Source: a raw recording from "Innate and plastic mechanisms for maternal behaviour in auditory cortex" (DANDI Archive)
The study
Isolated mouse pups emit ultrasonic distress calls, and virgin females can learn to retrieve them while co-housed with a mother and litter. The authors imaged calcium in excitatory or inhibitory auditory cortex neurons of females while playing tones, recorded pup calls, or calls morphed in tempo. 'Prototypical' calls have the most common interval between syllables.

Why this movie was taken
It is one of many recordings made at stages from naive baseline to days after first retrieval. Mouse NV54 (C57BL/6), a co-housed virgin, was imaged in vivo 24 h after first retrieving. Prototypical and non-prototypical calls were played (session label: j8a prototypical; j1a and j3a non-prototypical); sound times are not stored. One grey two-photon panel shows a calcium indicator (type not recorded) in excitatory neurons; cells brighten as calcium rises with firing. The clip is 232 frames over 59.14 s (about 3.9 per second), cut from the middle of a 1220-frame recording; clip time starts at 0 s. It has a 3-frame (0.8 s) running mean, which blurs fast changes, slight smoothing and fixed contrast with gamma 0.7. Motion and bleaching are uncorrected. Scale is not recorded; orientation may be rotated or mirrored.

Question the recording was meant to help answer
Which excitatory neurons, if any, change their calcium signal while pup calls of different types are played, at this stage of experience with pups?

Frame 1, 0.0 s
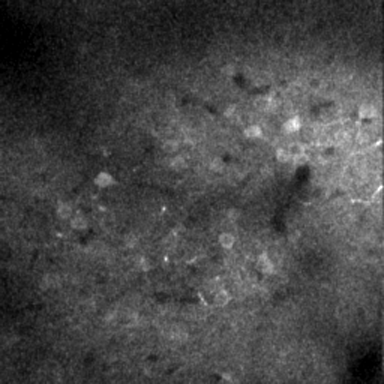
Excitatory neurons of the auditory cortex sit here in a living female that first retrieved pups a day earlier. Thalamic and cortical inputs drive these cells, while local inhibition limits how many fire and for how long. When a neuron spikes, voltage-gated channels admit calcium, which the indicator binds and reports as a rise over a fraction of a second and a slower decay. The experiment asks which cells respond to calls with prototypical or altered timing; other work from this field suggests that experience with pups broadens excitatory tuning to call tempo.

At the start, most somata stand only slightly above the neuropil, the mesh of labelled dendrites and axons between them. Several are rings, because the indicator is in the cytoplasm and largely excluded from the nucleus. A few are brighter and more filled, including two neighbours above the large dark vessel and one isolated cell across the field. They could be active, but strong expression, indicator in the nucleus or an optical section missing the nucleus would look the same. Bright threads and dots are probably dendrites or axons crossing the plane. Unlabelled blood leaves vessels dark, and the vessel's shadow dims nearby tissue. This is a baseline for comparison, not yet evidence of a response.

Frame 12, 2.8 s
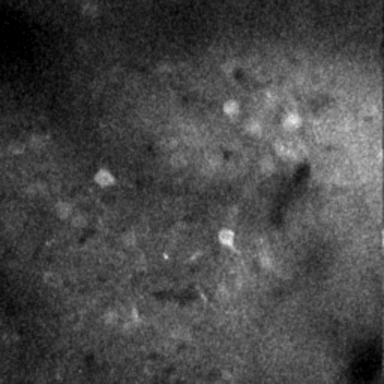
At least one excitatory neuron probably fires late in this interval. The ring-shaped soma below the large vessel fades by 1.5 s, returns near its starting level at 2.3 s, then becomes much brighter by 2.8 s, while its neighbours do not. Its centre stays darker, as expected for calcium entering cytoplasm that holds the indicator, and a proximal dendrite now shows. Earlier, a soma above the vessel brightens within about a second and stays bright, and a pyramid-shaped cell in the lower field appears around 1.5 s, then fades.

The tissue also shifts in depth: threads at the vessel's far side vanish and other faint somata come into view. The plane change may therefore explain the pyramid-shaped cell and part of the other rises; the ring cell's late, selective jump is the stronger case for spiking. The isolated soma remains bright throughout, so its level may reflect expression more than firing. Without sound times, none of this can be tied to a call.

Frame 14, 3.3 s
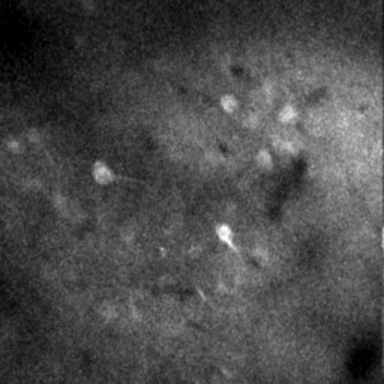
The ring cell's calcium stays high and probably still rises, as continued spiking or slow indicator kinetics would produce. Its soma brightens further by 3.1 s and holds to 3.3 s, while the proximal dendrite goes from faint to a thick, bright stalk. Back-propagating action potentials can open calcium channels in a dendrite, so the signal there could be part of the same event.

The optical section is moving through the tissue at the same time, however. The isolated soma looks larger and gains a thin process without brightening much, a cell beside the vessel's upper end sharpens steadily, and small dots and faint cells in the lower field fade. The ring cell's dark centre also fills in, which fits a section leaving its nucleus, so some of this interval's rise and much of the dendrite's appearance may come from depth. The first part of the jump came before the section had moved far, so it still points to spiking. The two bright neighbours above the vessel show no clear rise, so there is no sign of a population-wide response.

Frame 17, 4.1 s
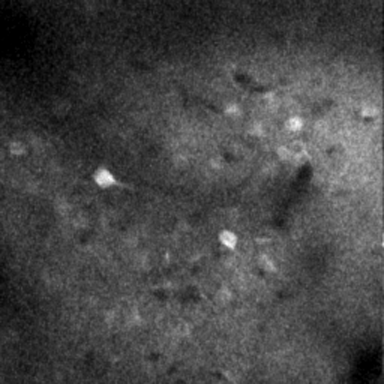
The brain moves sideways and in depth here, then comes back, and two neurons are brighter afterwards in almost the section they started in, which favours firing. Nearly all cells and vessels shift together, most strongly at 3.6-3.8 s, and blur as the running mean blends positions. By 4.1 s the paired rings beside the large vessel's upper end, the capillaries and the faint resting somata are back as in the first second. The soma that had appeared beside the vessel is gone, so it was probably a cell cut only during the excursion. Movement of the animal is a likely cause.

The ring cell's dendrite disappears within about half a second, which suggests that it had passed through the plane. Its soma, however, stays about three times brighter than in the same section during the first two seconds, as expected for calcium lingering after a burst. The isolated neuron is also more than twice its starting brightness by 4.1 s and fills in. Its jump coincides with the movement, so the onset is blurred, but a section that has returned does not explain the new level; it probably fired too.

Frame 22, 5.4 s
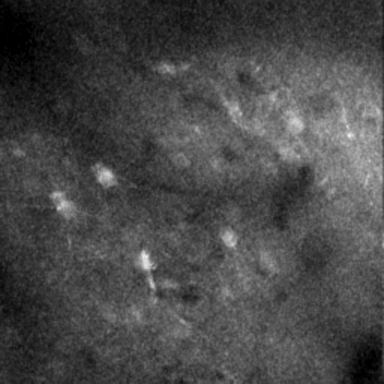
The ring cell clears calcium here, and two neurons brighten just as the brain moves again. While the section holds steady, to 4.6 s, the ring cell already dims and its dark nuclear centre is plain, and by 5.4 s it has lost about two fifths of its signal. A fall that starts before the movement fits calcium being pumped out after the earlier burst.

From 4.9 to 5.4 s the tissue shifts and blurs. An elongated soma with a thick process emerges in the lower field, soma-like profiles appear near the isolated neuron, and threads, probably dendrites or axons, show beyond the large vessel. All were faint or absent at 4.1-4.6 s, when the section was close to that of the first second. They could be cells entering a new plane or cells starting to fire, and these frames alone do not separate the two; both may be happening.

The isolated neuron stays bright until 4.9 s, then dims as its outline widens and doubles. The running mean would produce this by blending two positions, so it is not clear calcium decay.

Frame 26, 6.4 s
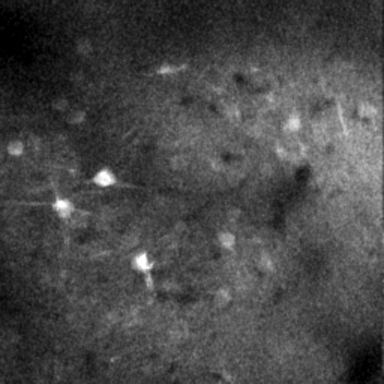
Three excitatory neurons become very bright within about a second and a half of each other, and at least part of this is probably firing. The elongated cell and the isolated neuron's neighbour were almost invisible when the section was steady at 4.6 s and are now among the brightest cells; the isolated neuron climbs to its highest level. The field is settling: the vessel, the paired rings and the capillaries are sharp again by 5.6-5.9 s. A resting ring touching the isolated neuron's neighbour keeps its usual faint level, so the section is not simply brighter there.

The side of the field holding the isolated neuron has not fully returned to its earlier section, however, and dendrites and threads show that were not seen before, so depth still adds to what appears. The 'pair' of somata seen a moment ago resolves into one soma with thin processes radiating from it, as expected if the section cuts the basal dendrites of a pyramidal neuron, now perhaps lit by calcium as well. Shared synaptic input, or arousal accompanying the animal's movement, could explain a joint rise. A round soma at the field's edge also fills in, while the ring cell dims only slightly.

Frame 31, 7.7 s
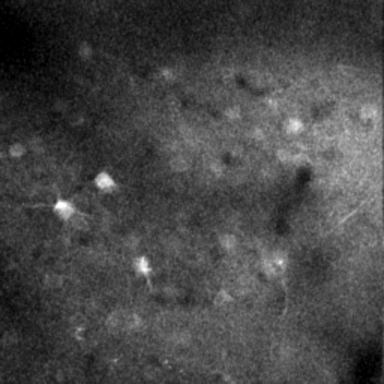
Calcium is being cleared in the neurons that brightened together, while another cell starts a rise. The elongated cell falls by about a third between 6.4 and 7.7 s, the isolated neuron by nearly a quarter, and the cell with radiating dendrites only slightly. Over the same time the paired rings, the capillaries and the quiet ring touching the radiating cell stay recognisable, and the section grows more like that of the first second. Smooth falls at different rates fit calcium extrusion after separate bursts better than one moving plane. The radiating cell's dendrites fade before its soma, as faster clearance in thin branches or a small change of depth would produce.

The new rise is a faint soma near the large vessel's lower end. From 6.9 to 7.4 s it brightens and gains a small, intense spot and a thin, curved process, both still present at 7.7 s. Calcium entry could light soma and process together. A thread beyond the vessel appears at the same time, though, and a brief shift blurs the field at 7.7 s, so a neurite entering the plane remains possible. The soma at the field's edge peaks near 6.7 s and fades.

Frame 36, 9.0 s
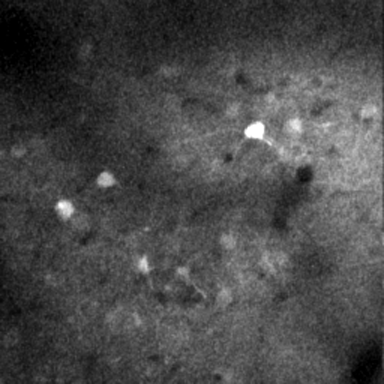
One excitatory neuron above the large vessel probably fires a strong burst. It is the dimmer of the two neighbours picked out at the start. Its soma is barely visible at 7.7 s, a faint ring by 8.2 s, intense by 8.4 s and the brightest cell in the field by 9.0 s, about a sevenfold rise. A burst of spikes could do this, each adding calcium before the last is cleared. The ring with its dark nucleus persists from 8.2 to 8.7 s, so the section still cuts the nucleus during much of the rise.

Depth explains it poorly. The round neighbour, the paired rings, the capillaries and the small dark vessel beside the cell keep their shape and brightness throughout. The thick dendrite and fine branches that light with the soma therefore probably carry calcium too, for instance from back-propagating spikes. The filled centre at 9.0 s may be display saturation.

The isolated neuron and the elongated cell keep dimming, which continues their calcium clearance. A small soma with a process brightens in the lower field by 9.0 s; it could be another, weaker event.

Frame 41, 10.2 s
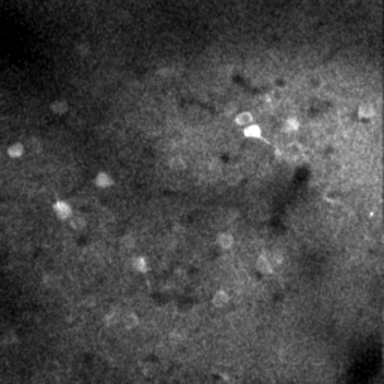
Two more excitatory neurons probably fire while the brightest one, above the large vessel, stays at the display limit. In the brightest cell calcium is either lingering after its burst or being renewed by more spikes; any decay or further rise in its soma is hidden.

A cell touching it appears as a faint ring at 9.7 s and sharpens to a bright ring by 10.2 s with a dark nucleus. Its other neighbours, the paired rings and the nearby capillaries do not change, so refocusing is a poor explanation and calcium entry the better one. The bright neighbour's own calcium is unlikely to be the source, because the ring has its own sharp outline. The soma at the field's edge rises about threefold from 9.0 to 9.7 s, its second rise of the clip, while quiet cells near it hold steady, which also fits firing.

A thread and a small intense dot light up beyond the vessel at 9.5-9.7 s. They are probably neurites, either active or briefly in the plane. The isolated neuron and the elongated cell continue to dim, with a small recovery in the elongated cell at 10.2 s.

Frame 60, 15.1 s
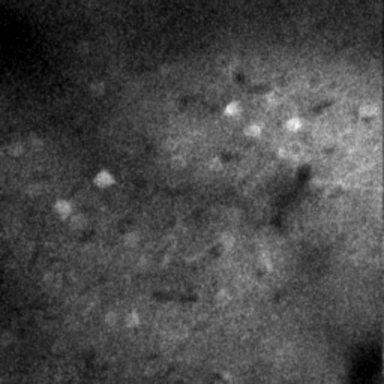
The bright neurons above the large vessel clear calcium here while others fire in turn. The brightest cell leaves the display limit by about 11.5 s and loses over half its signal by 13.6 s. The ring cell touching it dims by 11.0 s, recovers at 11.3-11.8 s and is nearly gone by 13.6 s. Their surroundings keep the same shape and brightness, so these falls fit calcium being pumped out after bursts.

The isolated neuron, after dimming to 11.5 s, climbs again to more than double by 13.8 s with its short process showing, a second rise that suggests renewed spiking. In the lower field, a ring-shaped soma with a dark nucleus brightens from 10.5 s, peaks near 12.3 s and fades over the next few seconds; it lies where the pyramid-shaped cell showed in the first seconds. The soma farthest from the vessel, which brightened early in the clip, rises again from 14.1 to 15.1 s.

The elongated cell and the soma at the field's edge fade gradually to near background. Quiet rings beside them remain visible, so loss of calcium explains this better than passage through the plane. The firing is staggered rather than joint.

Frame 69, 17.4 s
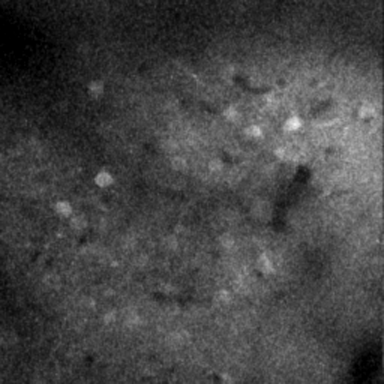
Of the bright excitatory neurons above the large vessel, the one farthest from it probably stops firing, or nearly so. Its soma is intense to 15.6 s, dimmer by 15.9 s and faint by 17.4 s, while the brightest neighbour nearer the vessel changes little. A fall spread over about two seconds fits calcium being pumped out. The paired rings, the capillaries and the quiet somata stay recognisable throughout, so loss of focus is a weak explanation.

Several fine structures light briefly against this steady background. A cluster of small dots near the isolated neuron, probably neurites, is bright from 16.1 to 17.2 s and then goes dark, and some lie where dots showed in the first second. Repeated, joint brightening at fixed places fits activity in one dendrite or axon crossing the plane several times, although a very small change of depth could reveal the same pieces. The isolated neuron dims by about a quarter and loses its pointed process, and its neighbour with the radiating dendrites also dims; both fit slow calcium clearance.

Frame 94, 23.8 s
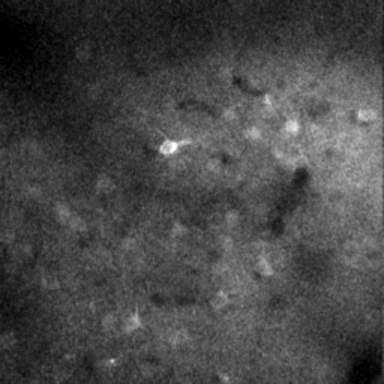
Three excitatory neurons give good calcium transients here, at two different times. The first two rise together. The middle of the bright cells above the large vessel, which burst about ten seconds earlier, goes from near its floor at 17.7 s to intense by 18.4-18.9 s, then fades until 23.8 s. The cell with radiating dendrites, beside the isolated neuron, doubles by 18.4 s and fades sooner. A fast rise and slower fall is what a spike burst would produce, and shared input could explain the joint rise. A brief jolt of the brain at 17.7-17.9 s coincides with the onset, but the section is back by 18.4 s with both cells still bright, so depth does not explain them. The isolated neuron dims smoothly across the whole interval, which fits calcium clearance.

The third is a faint ring at 21.8 and 22.8 s, then by 23.8 s the brightest cell in the field. Its darker nucleus remains visible, favouring calcium entry over simple refocusing, and its lit dendrites may carry calcium too. A triangular soma in the lower field also brightens weakly at 22.3-22.8 s. None of these rises can be assigned to a call.

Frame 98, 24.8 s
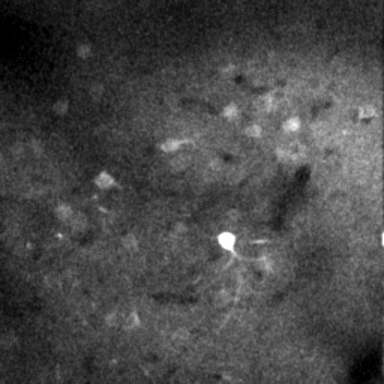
The ring cell below the large vessel's lower end, which first brightened near 2.8 s, probably fires a second and stronger burst here. Its soma is barely visible at 23.8 s, a faint ring at 24.1 s and intense by 24.6 s with its nucleus still dark, then reaches the display limit at 24.8 s. From 24.3 s the nearby thread stays in view and other somata change far less, so depth alone explains the rise poorly. The cell's branching dendrites emerge with it; they may carry calcium from back-propagating spikes, or partly lie in a slightly different section.

The section does shift a little around 24.3-24.6 s: the thread appears and the lower-field spot fades. The isolated neuron, whose soma now shows as a diamond-shaped ring and then fills in, more than triples over the interval, so it may be firing as well. The previously brightest cell dims by almost half within a second as its ring becomes an elongated, filled profile and its fine process is lost. Calcium is probably falling, with the small change of section adding to it.

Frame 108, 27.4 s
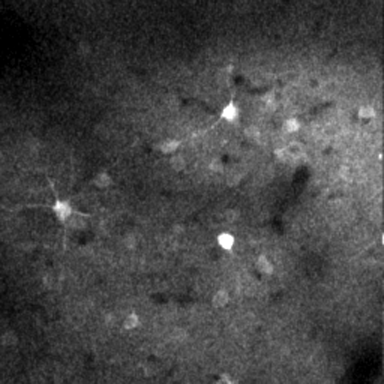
Three excitatory neurons gain calcium here, while the ring cell below the large vessel's lower end stays at the display limit. Its sustained signal fits slow clearance or further spikes. Its dendrites are mostly lost by 26.1 s while the soma stays intense; thin branches clear calcium faster than a soma, although a small change of section could also hide them.

Above the vessel, the soma farthest from it brightens to 25.6 s with a fine process, dims somewhat by 26.1 s, then becomes brighter than before by 27.4 s, when the long process returns along the same path. The paired rings and capillaries do not change, so renewed firing is the likely cause. Nearby, the cell that was brightest at 23.8 s brightens again to 26.1 s and then fades.

Next to the isolated neuron, the cell with radiating dendrites rises in two steps, to about 26.1 s and again from 26.9 to 27.4 s, when its dendrites reappear. The quiet ring touching it keeps its level, so firing is likely, the third rise for this cell. The isolated neuron meanwhile loses about half its signal, as calcium clearance would produce.

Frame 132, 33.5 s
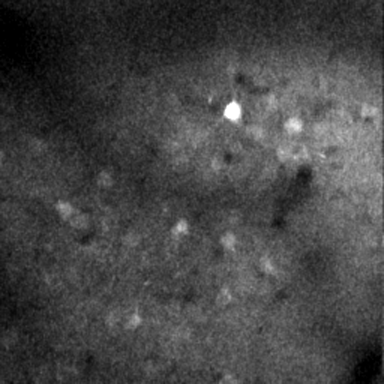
Excitatory neurons fire at staggered times here, and calcium clearance is plain. The ring cell below the large vessel leaves the display limit after about 28.5 s and fades to well under half by 32.5 s with nearly the same outline, while the paired rings at the vessel's upper end stay recognisable. That is what extrusion and buffering after a burst would produce.

A lower-field neuron, faint at 28.9 s, becomes a bright ring by 29.4 s and peaks near 30.0 s with its nucleus still dark, then fades over several seconds: a strong burst in a cell that had brightened weakly before. A triangular soma, dark at 30.5 s, appears at 31.5 s, peaks at 32.0 s with a fine process and is still clear at 33.5 s. Its fast rise and slow fall among unchanged neighbours favour firing. The soma above the vessel dims to about 31.5 s, then rises to the display limit by 33.0 s, suggesting renewed spiking.

The cell with radiating dendrites peaks at 27.9 s, loses its dendrites first and then fades for seconds, which fits clearance. Somata soften briefly near 33.0-33.5 s, a small movement that does not account for these changes.

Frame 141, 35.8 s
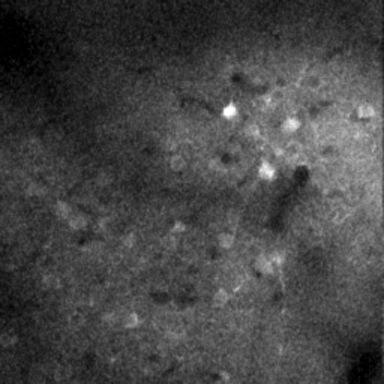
A neuron beside the large vessel's upper end probably fires. Its soma is barely visible at 34.6 s, clearer by 35.1 s and among the brightest cells by 35.8 s, about an eightfold rise. The ring-shaped cells next to it keep their shape and dark nuclei until 35.3 s and soften only slightly at 35.8 s, and the round bright neighbour above does not change. That favours calcium entry during spiking over a labelled cell coming into the section, although the rising soma looks filled rather than ringed.

Several other neurons are clearing calcium. The brightest cell above the vessel leaves the top of its plateau, its saturated area shrinking steadily. In the lower field the triangular soma, the ring cell and the cell that burst near 30.0 s all continue slow, smooth falls, and the quiet somata among them stay in view.

At 35.8 s the soma near the vessel's lower end, with its intense spot and long curved process, brightens again as it did at 6.9-7.7 s. Firing is possible, with depth not excluded because other fine threads change at the same time.

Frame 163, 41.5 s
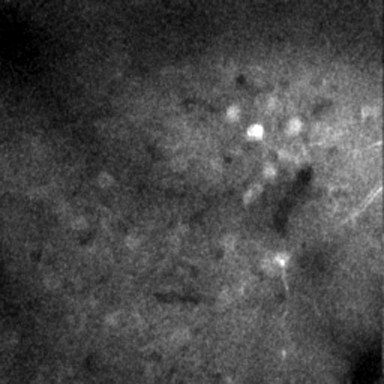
The middle neuron above the large vessel fires a third strong burst, giving one of the clearest cases so far. Its soma is faint to 37.6 s, distinct as a ring by 38.7 s and at the display limit by 39.4 s. The paired rings and a thread beside the neighbouring soma stay recognisable, so depth explains that jump poorly. The thick process that lights up, the same one as in the first burst, may carry calcium from back-propagating spikes. This rise comes about twenty seconds after the cell's second one, which had followed the first by about ten.

Two other neurons clear calcium meanwhile. The one beside the vessel's upper end stays bright to 37.6 s, then loses over half its signal by 40.5 s, as does the soma farther from the vessel. The rings persist from 38.7 to 40.5 s, which favours decay and strengthens the case that both had fired. These opposite changes argue against a shared rise in this group.

By 41.5 s the section has shifted slightly: the rings blur, and an elongated soma and a long neurite appear beside and beyond the vessel. The active cell's fainter process, and the renewed brightening of the soma with the intense spot below the vessel, are therefore not secure calcium changes.

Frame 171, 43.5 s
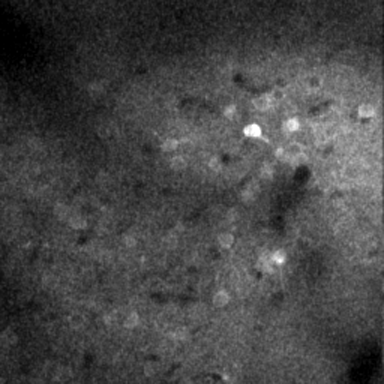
Two excitatory neurons give probable calcium rises as the brain settles after its small shift. To the side of the bright group, the cell that was brightest at 23.8 s is dark at 41.7 s, a distinct ring with a short process at 42.2-42.5 s, fills in by 42.8 s and is dimmer by 43.3 s. Quiet somata beside it hold their level, so weak firing is more likely than passage through the plane, although the paired rings sharpen at the same time. The soma with the intense spot near the vessel's lower end stays bright to 43.3 s, after the section has returned to normal, which supports calcium entry there and starts to fade only at the end.

The strongly active neuron above the vessel stays at the display limit, about four seconds after it first reached it; slow clearance or repeated spikes could sustain this. Its process returns as a thin line by 42.5 s and thickens by 43.5 s. The long neurite beyond the vessel and the elongated soma beside it fade as the section settles, so both may have been shown by depth, and the fall in the cell beside the vessel's upper end is not secure decay for the same reason.

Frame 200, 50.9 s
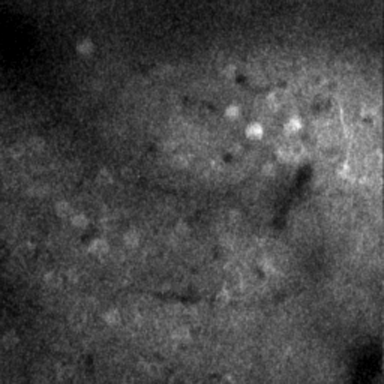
The strongly active neuron above the large vessel clears its calcium and then fires again. It leaves the display limit after about 45 s and fades to near its floor by 48.6 s, while the paired rings stay recognisable and its bright neighbour hardly changes. It then triples between 49.2 and 50.2 s, its fourth burst. The four rises have come about 10, 21 and 11 s apart, as if tied to something that recurs roughly every ten seconds and was missed once.

Other cells change too. The soma with the intense spot fades smoothly from 43.5 s, as clearance would produce. Beside the isolated neuron's neighbour, a quiet ring becomes intense by 48.4-48.6 s with its nucleus still dark, then fades. A second soma next to it, dark at 48.4 s, is bright by 49.2 s and fades more slowly. Their rise among unchanged rings favours firing.

Beyond the vessel, neurite fragments at 48.4-49.2 s give way to a soma with long dendrites at 49.7-50.2 s. It fades over the next second, dendrites first. Calcium filling the whole cell during spiking is plausible, but the section shifts slightly at 49.2-49.9 s and other threads appear then, so depth may have helped to reveal it.

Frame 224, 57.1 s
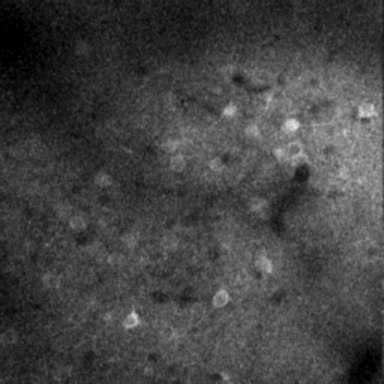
The strongly active neuron above the large vessel clears calcium again, which supports the view that it spiked anew around 49.5 s. Its soma fades in steps from 52.0 s to faint by 56.1 s, while its bright neighbour stays intense and the paired rings remain recognisable. A selective fall over several seconds fits calcium extrusion after a burst.

The isolated neuron, almost dark since about 36 s, probably fires. It is barely visible at 51.5 s, a bright diamond-shaped ring with a dark nucleus at 52.2 s, brightest near 52.5 s and more filled with fine processes by 53.0 s, then fades to 57.1 s. The quiet rings near it do not change. An intense dot and nearby neurites in the lower field brighten and fade with it, at the places where they showed in the first second. The soma at the field's edge also rises, peaking near 52.2 s.

The soma above the vessel farthest from it brightens briefly near 54.8 s. Two lower-field neurons brighten late: the one that burst near 30.0 s appears as a ring by 56.3 s and holds to 57.1 s, and another brightens while keeping its ring. The section is steady here, so spiking is likely for the first and possible for the second.

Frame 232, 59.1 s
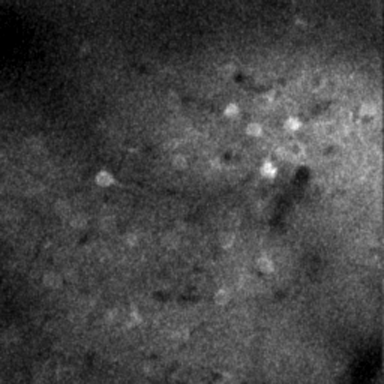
The neuron beside the large vessel's upper end probably fires again as the clip ends. Its soma, which was bright at 35-38 s, is barely detectable at 58.1 s, distinct by 58.9 s and among the brightest cells by 59.1 s, while the paired rings next to it stay recognisable and its bright neighbours hardly change. Calcium entry fits this selective rise. A thread beyond the vessel is lost by 58.9 s as a small intense dot appears, but the cell's surroundings barely alter, so depth can have contributed little.

Across the field, the isolated neuron becomes a clear ring by 57.9 s and bright by 58.4 s, with a process visible by 58.9 s. A rise that lasts while the landmarks around it hold suggests a new burst. Two lower-field neurons dim together between 57.3 and 57.9 s, faster than most falls in this clip, as the rings blur. A small movement may have added to calcium clearance there.

The clip thus supports scattered, mostly staggered firing by individual excitatory neurons, several of them more than once, but without sound times it cannot show which call types, if any, drove them.

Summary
Excitatory neurons of the auditory cortex integrate thalamic and cortical input under local inhibition. When they spike, calcium enters quickly and is cleared over seconds, and the indicator follows both. The movie shows more than a dozen somata brightening at different times, several of them repeatedly, with no population-wide rise. The middle cell above the large vessel bursts four times (rises at 8.2, 18.3, 38.9 and 49.5 s). The soma farther above it rises near 1, 14-15 and 25-27 s and again at 32-33 s; the ring cell below the vessel's lower end rises at 2.8 and 24.3-24.8 s; the cell beside its upper end at 35-36 and 59 s. Across the field, the isolated neuron and its neighbour with radiating dendrites rise several times each, and a lower-field cell peaks at 30.0 s. Rises take about a second and falls several, as after spike bursts. The brain moved strongly only at 3-6.5 s. Later shifts were small and brief (near 17.8, 24.4, 37.6, 41.4 and 49.6 s), and the vessels, paired rings and quiet somata kept returning to the same section. Movement therefore blurs some onsets and may explain some brief threads and dots, but not the long somatic rises and falls.

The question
Partly, and mainly its first half. Individual excitatory neurons clearly change their calcium while the calls session runs: the four bursts above the vessel, the burst at 24.3-32.5 s and those at 29-33 s and 35-40 s are the best evidence, because their surroundings stayed constant. The middle cell above the vessel is the best candidate for a cell tied to the sounds, because of its regular timing. The movie does not show that any cell responded to a call, or preferred one type: sound times are missing, so firing evoked by prototypical calls, by non-prototypical calls or spontaneously could look the same. Movement leaves the onsets at 3-6 s uncertain. One recording at one stage also cannot show whether pup experience changed these neurons. In other co-housed virgins, bulk auditory cortex responses to calls grew up to first retrieval and were lower 24 h later (PMC8387235).

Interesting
1. The middle cell above the vessel rises at intervals of 10.0, 20.6 and 10.6 s, all close to multiples of 10.3 s. In another recording of the same field and stage with only prototypical calls, the same cell rises about every 10 s (intervals 9.9-10.6 s) without a gap. A repeated sound trial could pace it, and the missing burst near 28.6 s could be a call it does not prefer or a simple failure; an internal rhythm is not excluded. The regular timing is fairly secure, a sound response moderately likely, a preference between calls unknown. Logged sound times would test this.

2. The isolated neuron, its neighbour and the elongated cell brighten within about two seconds at 4-6 s, as the brain moves. They stay bright after the section returns and then fade at different rates, so they probably fired. Shared input, or arousal linked to the movement, could join them; in mice, brief whisking bouts come with subtle whole-body twitches (PMC13326863). Confidence is moderate. Video of the animal, and many more movements, would help.

3. The isolated neuron falls from its peak near 6 s, with smaller rises on the way, to almost nothing at 36-50 s, then rises at 52 and 58 s. Apart from its own rise near 48.6 s, a quiet ring nearby keeps the same brightness, so neither fixed high expression nor a tilt of the tissue explains this well. Its firing probably became rare for a while and then resumed. Confidence is moderate; a calcium-independent marker imaged alongside would test it.

